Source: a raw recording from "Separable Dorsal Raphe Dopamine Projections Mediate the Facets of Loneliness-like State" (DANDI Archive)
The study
The authors ask how dorsal raphe dopamine input and 24 h of social isolation affect the way central amygdala neurons represent social and non-social stimuli. Freely moving DAT-Cre mice explore a three-chamber arena for 5 min, then for 10 min with an unfamiliar juvenile mouse under one cup and a new object under another. Sessions are group-housed, with or without red light on dopamine axons, or after isolation.

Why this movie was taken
It is one of many sessions, not chosen for its content. It is a control: male C443 (P117, intermediate rank), group-housed, no red light, dopamine neurons expressing tdTomato and no opsin. Amygdala neurons express GCaMP7f (brighter when active), imaged by one-photon miniature microscope through a GRIN lens. Left: spatially band-pass filtered, motion-corrected fluorescence. Right: each pixel minus its 25th percentile in this clip, lightly smoothed; brighter means a larger rise. An outer ring is the lens rim, which can flicker with motion; dark halos round active cells come from the filter. The clip has 200 frames, 0.3 s apart (six raw frames averaged; 20 frames/s assumed, file states 25), 0-59.7 s, starting 8.4 min into a 16 min recording, by protocol with juvenile and object present. Approach times and scale are not given. Bleaching is uncorrected.

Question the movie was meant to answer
Which central amygdala neurons, if any, change their fluorescence during this minute, when and where?

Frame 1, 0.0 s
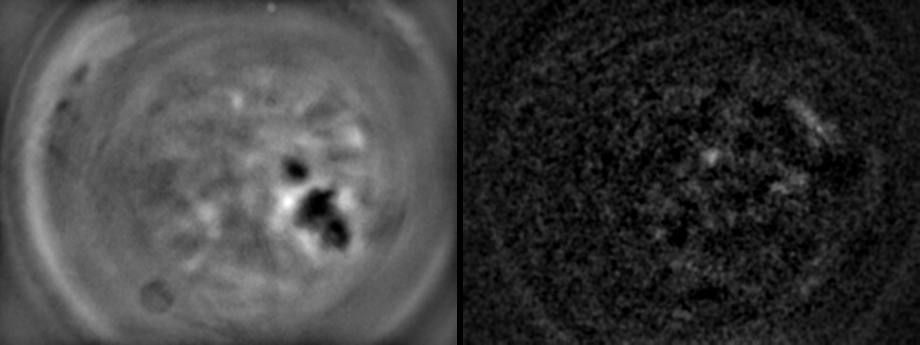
The central amygdala is a cluster of mostly GABAergic neurons that inhibit one another and project to brainstem, hypothalamic and extended-amygdala targets, shaping how an animal responds to salient or threatening stimuli. Dorsal raphe dopamine neurons send axons here, and dopamine probably adjusts how easily these cells fire. In this control male the dopamine neurons carry only tdTomato and no light is delivered, so any activity reflects the amygdala's ordinary inputs as he explores with a juvenile and an object present. When a neuron fires, calcium enters through voltage-gated channels and binds GCaMP7f. The reporter brightens within a fraction of a second and fades more slowly, so it smooths over single spikes.

At the start the network is mostly quiet. One compact, soma-like spot near the centre of the field stands modestly above its own low level, probably a neuron with raised calcium. A fainter, patchier rise to one side could be one or two cells or out-of-focus neuropil. The oblique streak nearer the lens edge is too long for a soma, and may be a process, a vessel margin or tissue motion. The very dark patches beside bright tissue are probably absorbing vessels or blood, deepened by the filter, and need not mean silenced cells.

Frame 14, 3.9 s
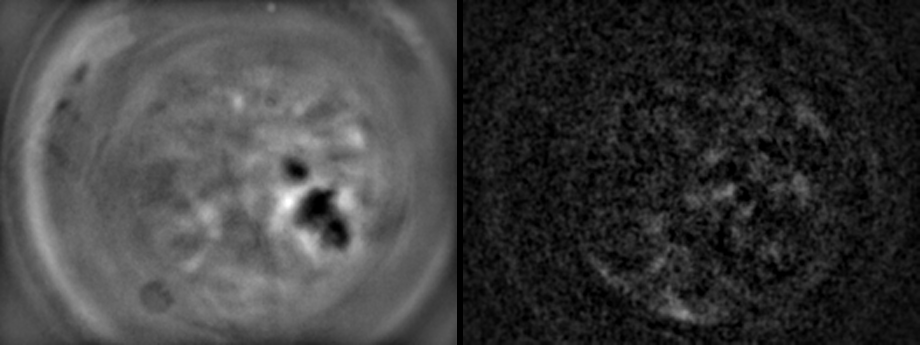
Activity in this patch of amygdala probably involves one cell and then a second, with no sign of a network-wide burst. The central soma-like spot is already raised at the start, stays so for about 3 s and has fallen to little more than half by 3.9 s. That persistence in one place strengthens the reading of a real neuron, probably firing repeatedly at first and then clearing calcium as firing slowed.

A second compact spot, beside the large dark patch, is up at 2.7 s, still bright at 3.3 s and mostly faded by 3.9 s, consistent with a brief burst in another cell. It borders very steep contrast, though, so a small tissue shift could contribute. The two signals overlap, and their order might reflect inhibition or simply separate inputs; two cells cannot tell us which.

The oblique streak fades as arcs appear near the opposite lens edge, which favours tissue or focus movement over neural firing. The small new patches at 3.9 s are therefore uncertain.

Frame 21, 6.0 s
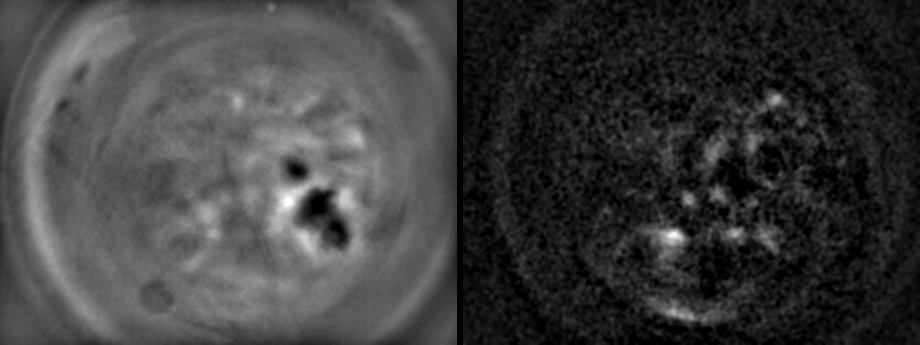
Several amygdala neurons now appear to be active at once, which weakens my earlier reading of activity passing from cell to cell and the hint of mutual inhibition behind it. The strongest candidate lies among the bright soma-like spots across from the large dark patch. A diffuse glow there at 4.5–4.8 s gives way to a compact spot by 5.4 s, which keeps brightening through 6.0 s. A climb this long probably means repeated spikes, with calcium entering faster than the cell clears it; the early glow may be neuropil or out-of-focus cells.

Two smaller central spots and one bordering the dark patch also stay in place through 5.4–6.0 s, as expected of separate cells. Their overlap might reflect shared excitatory input or disinhibition, though no behaviour is available to link it to.

Movement may still contribute: the arc near the lens edge persists, so the broader patches around the dark areas are less secure.

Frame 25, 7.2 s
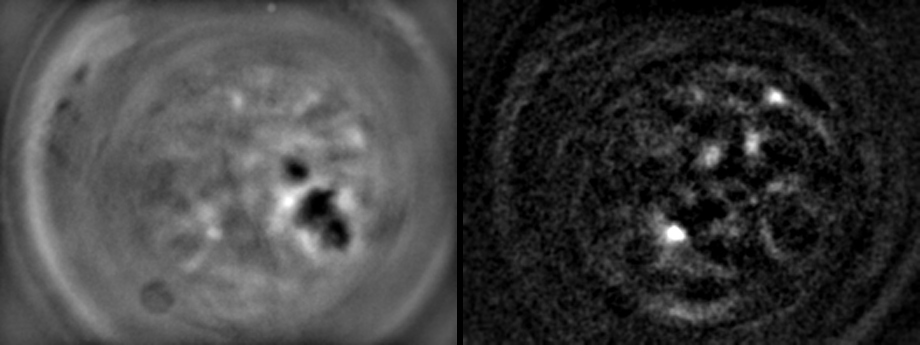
The strongest neuron is still gaining calcium: its rise above baseline grows by about two-thirds from 6.0 to 7.2 s, and it now stands out as a compact soma even in the filtered fluorescence. With GCaMP7f able to dim within a second or so once firing stops, a rise this long probably means that excitatory drive is still producing spikes.

The set of active cells around it is changing. A spot toward the lens edge and two near the small dark patch strengthen over about a second. One of those two lies where the central spot glowed at the start, so that neuron has probably resumed firing. The two small central spots meanwhile lose about half of their brightness. Distinct subsets of neurons may be receiving different inputs; inhibition from the rising cells onto the fading ones is possible but untested.

A focus shift could contribute, since the two patches near the small dark one sharpen as concentric arcs spread. The spot bordering the large dark patch dims by only about a third and stays in place, while a thin curved rim nearer the patch changes beside it; the rim is probably edge movement, and the spot a weakly active cell.

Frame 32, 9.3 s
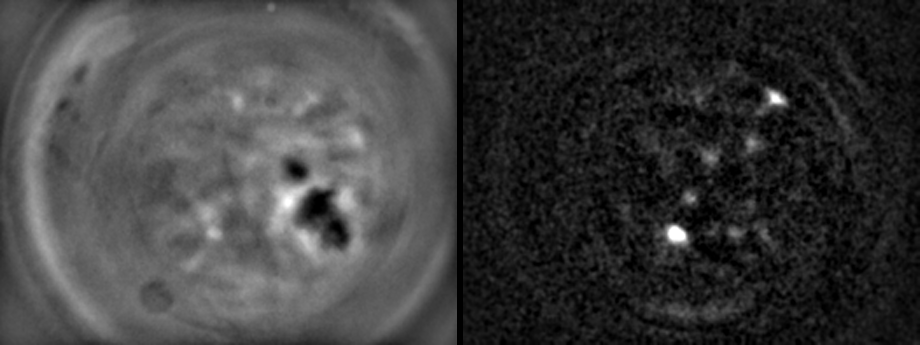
Two amygdala neurons now hold high calcium while the activity around them thins out. The strongest cell and the one toward the lens edge stay bright and fixed in place through 9.3 s, even as the arcs and broad haze subside. This makes tissue movement an unlikely cause of their signals. The lens-edge cell holds a plateau for more than 2 s, which probably requires continued spiking, since calcium would otherwise be cleared. The strongest cell, beyond the display ceiling in the change map, peaks near 8.1 s in the filtered fluorescence and is about a fifth lower by 9.3 s, so its drive has probably begun to ease.

The two patches near the small dark one lose about half of their brightness by 8.4 s, alongside the arcs, so some of the strengthening I credited to them was probably focus shift. Compact spots remain, and the central one largely recovers by 9.0 s, so modest activity there is plausible.

The small spot near the strongest cell regains full brightness by 8.4 s and dims slightly by 9.3 s. It is one of the two small central spots seen fading at 7.2 s, so this is renewed firing in the same cell. Its overlap with the strongest cell offers no sign of inhibition between them.

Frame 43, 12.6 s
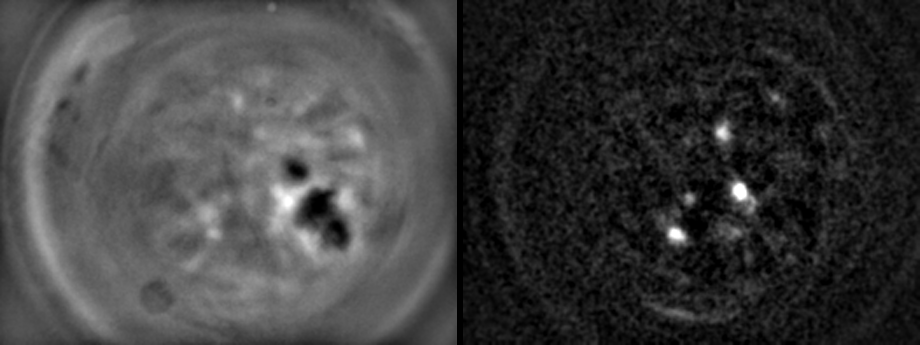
Two further amygdala neurons have switched on while an earlier one winds down. One beside the large dark patch is faint at 12.0 s and reaches the display ceiling by 12.6 s. Another, past the small dark patch toward the lens edge, goes from undetectable to bright in the same 0.6 s. Such steep, compact rises suggest dense spike bursts. The small spot near the strongest cell, which had sunk to less than half by 11.1–12.0 s, climbs again in the same moment. The near-coincidence of three rises could reflect a shared input or chance. An arc at the lens margin still signals some movement, but the other active cells hold position, so movement alone is unlikely to explain them. The dimmer patch touching the first cell could be a neighbour or its process.

The lens-edge neuron fades over about 3 s, slower than GCaMP7f unbinding alone, so its firing probably tapered. The strongest cell stays active, but by 12.6 s it has fallen to little more than half of its peak. The small spot near it now looks less like one brief burst than a weakly active cell that fires in repeated bouts. The weak spot bordering the large dark patch also persists in place.

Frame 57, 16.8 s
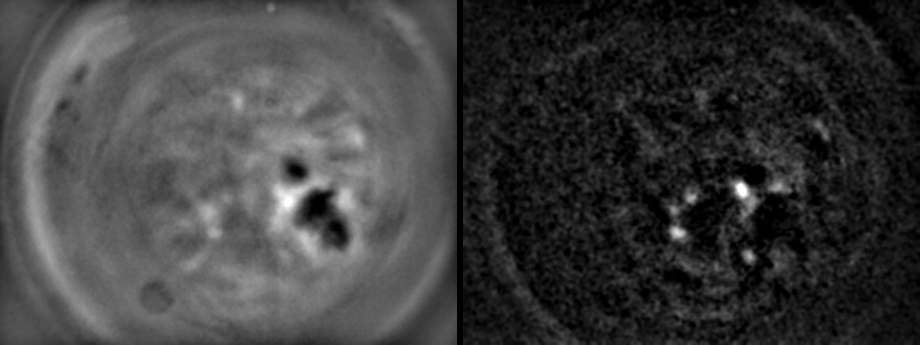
Amygdala neurons activated within the same second now follow different time courses, which weakens the idea of one shared input driving both. The cell past the small dark patch falls to half of its peak by about 14.1 s and to a trace by 16.2–16.8 s, consistent with a short burst followed by calcium clearance. The cell beside the large dark patch stays at or near the display ceiling through 16.8 s; in the filtered fluorescence it has lost only about 30% of its peak in 4 s. A decline that slow probably requires continued spiking, from sustained drive or its own excitability.

The patch touching that cell gains its own peak by 15.3–16.2 s without a matching rise in the cell, so a separate neighbour is now likelier than a process. Another neuron, farther along beyond the large dark patch, appears between 14.7 and 15.3 s, then fades in place, suggesting a brief burst.

The previously strongest cell dims to about half of its 12.6 s level but remains active, so its firing is probably tapering. At 16.8 s, darkened patch borders and rim arcs signal movement, so the new glow around them is weak evidence of firing.

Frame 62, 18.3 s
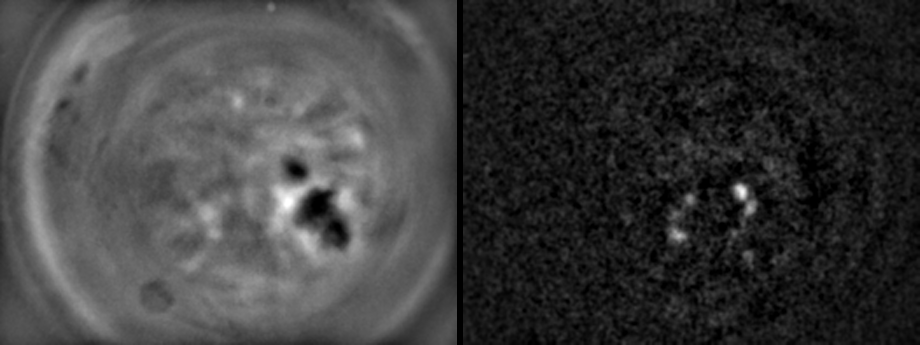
The active group of amygdala neurons is winding down, with few new recruits, as the tissue settles. Rim arcs and patchy glow largely disappear by 17.7 s, including the glow across the small dark patch, so that glow was probably movement and not firing. The cell beside the large dark patch remains the brightest and stays in place; it has needed over 5 s to fall to about half of its peak, which probably still requires spiking.

Its neighbour becomes a compact body at 17.4–18.3 s, clearly separate from it. This supports two cells, though the sharpening may come from refocusing and not extra calcium.

The formerly strongest cell dims gradually and the weak spot near it also slips, so both probably keep firing at lower rates. The neuron beyond the large dark patch keeps fading along the course it began at 15.6 s, halving in about 1.5 s and then lingering faintly. That course runs through the 16.8 s jolt, so it fits calcium clearance after a short burst better than displacement. Nothing suggests a common shut-off by inhibition.

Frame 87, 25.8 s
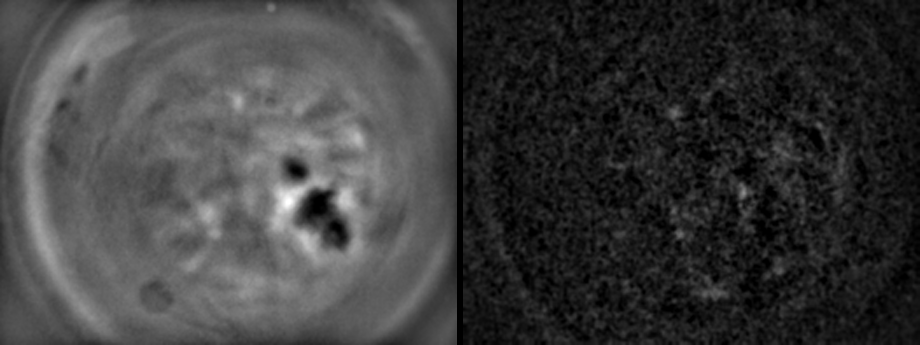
The active group of amygdala neurons falls almost silent, ending an episode in which some cells stayed active for well over 10 s. The cell beside the large dark patch fades throughout: it still holds a little over half of its peak at 20.7 s, about 8 s after switching on, and is near a trace by 25.8 s. Fading this slow outlasts GCaMP7f's own decay, so its spiking probably tapered off.

Its neighbour, the formerly strongest cell and the weak spot near it follow the same overall decline. All three are lower around 20.7 s and partly return by 22.2 s; the haze at 20.7 s makes a focus shift likelier than a pause in firing. Their shared fall could reflect waning common excitation or growing inhibition, so my earlier doubt about a common shut-off was premature, though neither cause is shown.

Against this decline, one compact spot farther inward rises in calm tissue from about 21.3 s, peaks near 23 s and fades slowly, so it is probably a weakly active cell. Elongated patches near the lens edge appear at about the same time. Their shape suggests edge movement, but they also build and fade over seconds with little mottling, so blurred cells cannot be excluded.

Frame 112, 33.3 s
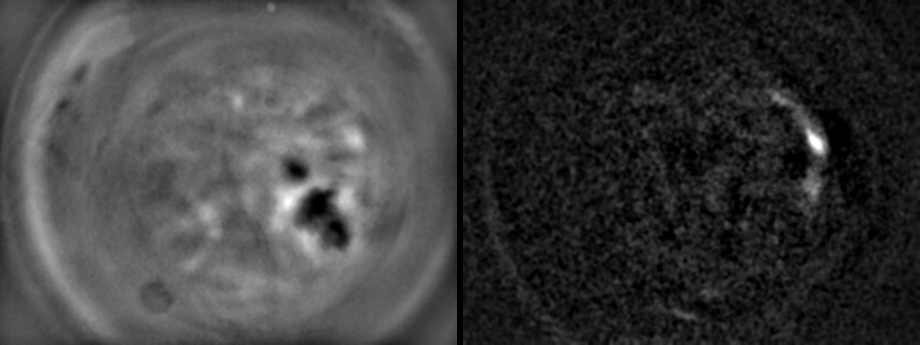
After the near-silence, a single amygdala neuron dominates. This compact cell toward the lens edge is undetectable at 27.0 s, clear by 28.2 s and bright at 29.4–30.9 s, then dims by 32.1 s. It lies exactly where the lens-edge cell was active at about 6–12 s, so the same neuron has probably fired again, this time without its earlier companions. Holding high calcium for a few seconds probably required repeated spikes, and its isolation suggests a selective input or intrinsic excitability, with no sign of a population-wide drive.

By 33.3 s, a bright curved band follows the nearby lens margin. Its core goes from nothing to the display ceiling between 32.1 and 33.0 s in fairly calm tissue, as a second neuron stretched by off-axis lens blur would. The upper tail runs back to the first cell, which is still fading. The lower tail was glowing weakly by 31.2 s, before the core, so it could be another blurred cell, a process or an edge effect. The dark strip alongside may be the filter's halo or some displacement.

An elongated patch near another lens margin stays in place through 29.4 s, then fades. My movement reading of such patches may have been too firm; a weakly active, blurred cell is also plausible.

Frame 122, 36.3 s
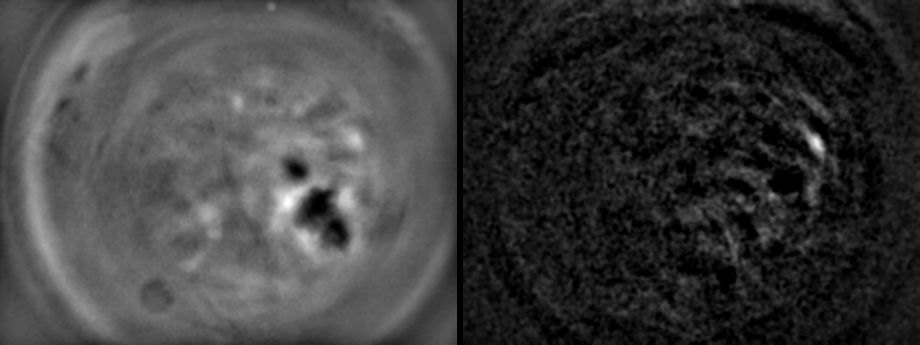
One off-axis amygdala neuron is probably still holding calcium while its neighbours stay quiet. The bright core beside the lens margin keeps its place for 3 s. It loses about a quarter of its brightness in one step at 34.2 s, just as mottling and rim glow appear, then stays nearly level through 36.3 s, across both calm and jolted frames. The step coincides with movement and may be partly a change of focus, but a signal that outlasts the jolts is hard to explain by movement alone. My doubt at 33.3 s about the core being a cell now looks too strong. Staying level for 2 s after a rapid rise probably requires continued spiking, since GCaMP7f would otherwise dim.

The flanking tails fade unevenly: the upper, which includes the fading lens-edge cell, is mostly gone by 34.8 s, while the lower persists to 36.3 s. The lower one may be a second blurred cell or neuropil, though edge distortion could stretch one source.

A faint spot farther inward at 35.4–35.7 s is too weak to call firing. The patchy signals at 34.2 and 36.3 s, paired with darkened borders, are probably tissue movement, with no evidence of population recruitment.

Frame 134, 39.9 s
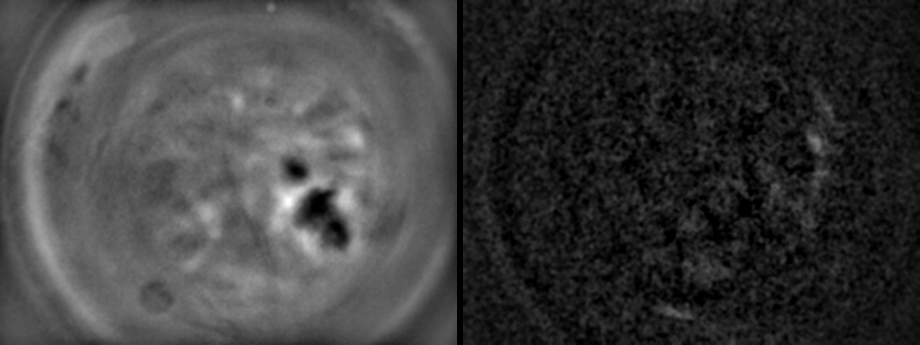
The off-axis amygdala neuron is probably clearing calcium at last while the rest of the network stays mostly quiet. The core beside the lens margin dims from 36.9 to 38.7 s, rebounds at 39.0–39.3 s just as rim arcs and mottling return, then falls again by 39.9 s as they vanish. Movement therefore inflates the signal for moments at a time, and the dark strip flanking it comes and goes too, as expected if a steep tissue edge shifts. The rebound is small, however, about a sixth of the core's peak. Comparing calm moments alone, the core falls to about half between 36.0 and 39.9 s, which movement does not account for. A fall this slow outlasts GCaMP7f's own decay, so spiking probably tapered. The faint glow left in calm tissue at 39.9 s fits residual calcium or weak firing.

Near another lens margin, a small elongated patch emerges by 39.3 s and remains at 39.9 s although the arcs have gone. That persistence makes a blurred, newly active neuron plausible, but the onset coincided with movement, so firing is unproven.

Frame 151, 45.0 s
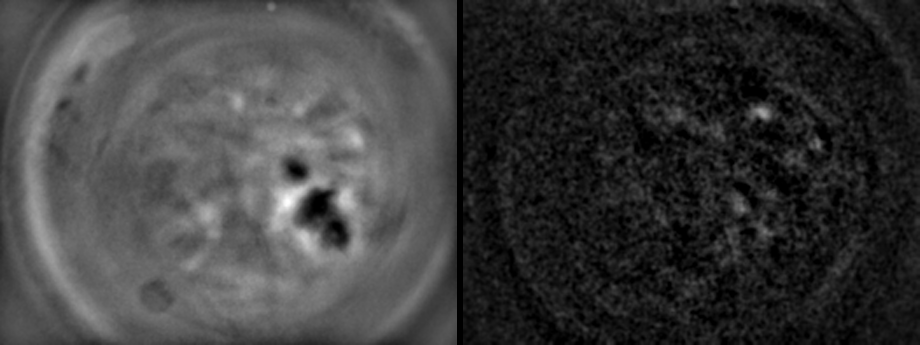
The amygdala network remains near its low level, and the off-axis cell goes on losing calcium. The core beside the lens margin stays close to its 39.9 s level through 42.0 s, then sinks to a diffuse trace by 44.1 s, a small fraction of its peak. Its apparent returns at 40.8–41.7 s and 45.0 s, when the neighbouring dark strip reappears, involve little added brightness, so they are probably contrast changes from small shifts and not new spikes. The small spot between the two dark patches at 40.8–41.7 s borders steep contrast, so it is weak evidence of firing.

The elongated patch near the other margin lasts through 42.6 s and dims over the next second or so. That is compatible with modest activity and calcium clearance, but arcs around it leave firing unproven.

By 45.0 s, a compact spot appears beyond the small dark patch, toward the lens edge. It rises from 44.4 s, before broad mottling develops, so a neuron beginning a calcium transient is plausible. Local darkening beside it and simultaneous patches elsewhere, including beside the large dark patch, leave a tissue shift possible; persistence once the tissue settles would favour calcium entry.

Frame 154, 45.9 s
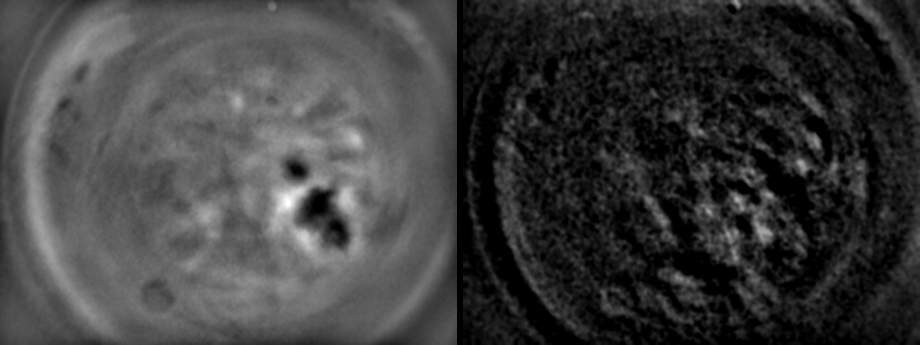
The tissue is probably shifting under the lens, with no clear evidence that amygdala neurons are being recruited. Between 45.3 and 45.9 s, mottling builds steadily across much of the field as arcs strengthen on opposite sides of the rim, and bright patches gain adjoining dark strips of similar orientation. Shared synaptic drive could raise calcium in many cells, but it would not move the lens-rim signal or produce these paired borders. A head or body movement by the mouse might cause the shift, though behaviour is not shown.

The spot beyond the small dark patch dims by 45.3 s and is hard to distinguish by 45.9 s, so it shows no sustained burst. Because it fades while movement grows, a brief, weak calcium transient remains possible.

Spots bordering the large dark patch persist and strengthen. Modest firing could contribute, but the steep contrast there makes displacement the likelier cause until the tissue settles.

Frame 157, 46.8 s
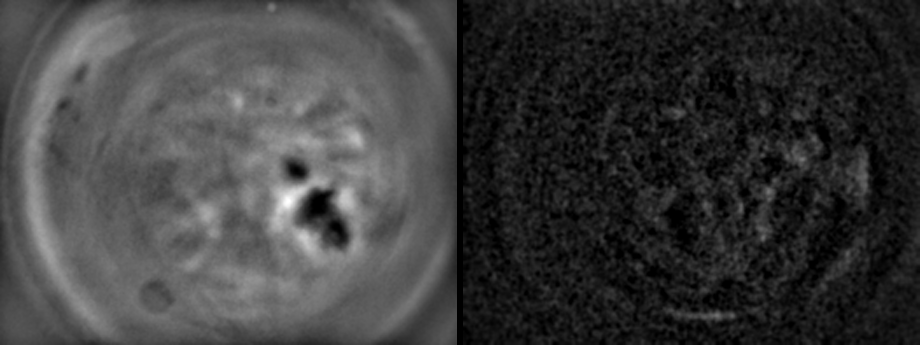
The amygdala neurons are near their low level again, and the widespread brightening of the last second was almost certainly tissue displacement. Mottling and rim arcs hold through 46.5 s, then collapse together within one 0.3 s step. Many cells would not normally clear calcium in such unison, and firing would not reset the rim, so the tissue probably snapped back to its usual position.

That settling also tests the spots bordering the large dark patch. They lose most of their brightness with the arcs, so displacement accounts for most of their signal; a faint, elongated trace beside the patch leaves room for only weak activity.

Beyond the small dark patch, a dim glow remains once the tissue is calm, compatible with slight residual calcium in a neuron there, but too weak to call a burst. The diffuse glow beside the nearby lens margin also outlasts the jolt. It could be a blurred, weakly active cell, though incomplete return of the tissue remains possible, since a thin bright line persists at another margin.

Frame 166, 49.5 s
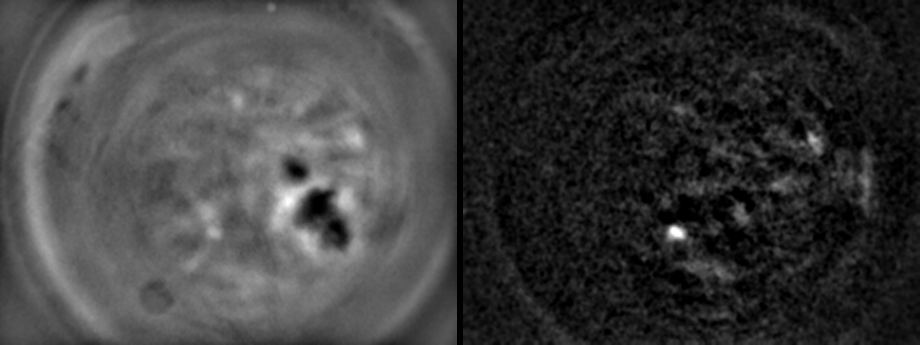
One amygdala neuron starts a clear calcium response while the rest of the network stays near its low level. It lies among the soma-like spots across from the large dark patch, in the same place as the strongest cell of the earlier episode, so it is very probably that cell firing again. It is not distinguishable at 46.8 s, clear by 47.4 s and climbs through 48.6 s; its filtered fluorescence peaks near 48.9 s and is still high at 49.5 s. It stays compact and fixed, so movement is an unlikely cause. A rise of nearly 2 s probably reflects repeated spikes adding calcium faster than the cell clears it, from selective input or release from local inhibition.

At 49.5 s, a spot brightens abruptly in the place of the earlier off-axis core beside the lens margin. Mottling with dark borders appears simultaneously, so renewed firing there is not yet proven, although the change already exceeds what earlier jolts added at that site. The diffuse glow near the lens margin persists through the calmer frames, compatible with weak activity or incomplete tissue return.

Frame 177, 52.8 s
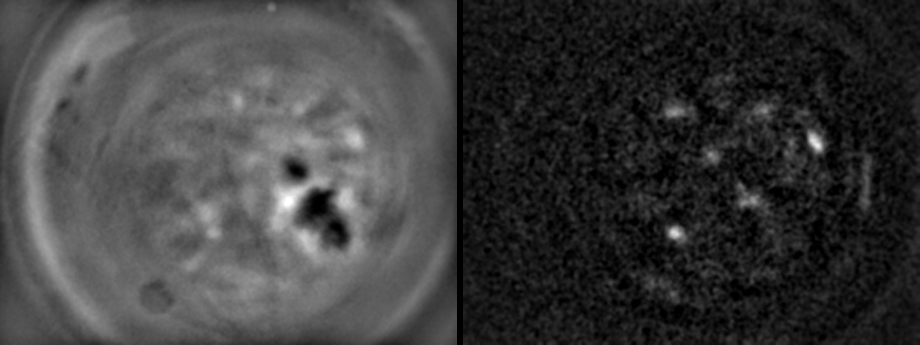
A second amygdala neuron has joined the first, and both keep calcium high for seconds. The off-axis cell beside the lens margin reaches the display ceiling by 50.1 s and stays bright and fixed at 50.7–51.0 s, after the mottling collapses. That persistence makes a spike burst the likelier cause, so my doubt at 49.5 s was too strong, though movement may have sharpened its onset. It loses about a quarter of its brightness by 51.6 s and then levels off, while the first cell declines more steadily. Such slow changes outlast GCaMP7f unbinding alone, so both probably keep spiking. Their long overlap gives no sign of one silencing the other, and could reflect shared or separate excitation.

A third site switches on at 51.0 s in calm tissue: a compact spot where the cell beside the large dark patch had been active. It reaches only about a quarter of that cell's earlier peak and fades slowly, so the same neuron probably fires weakly. By 52.8 s the signal spreads toward the place of its neighbour, which could be a second cell or displacement at that steep border.

Several other weak spots appear by then, with the rim calm. One farther inward has lingered faintly since about 50.7 s, as low-rate firing might produce. The central spot is newer and lies where a cell was active at the start.

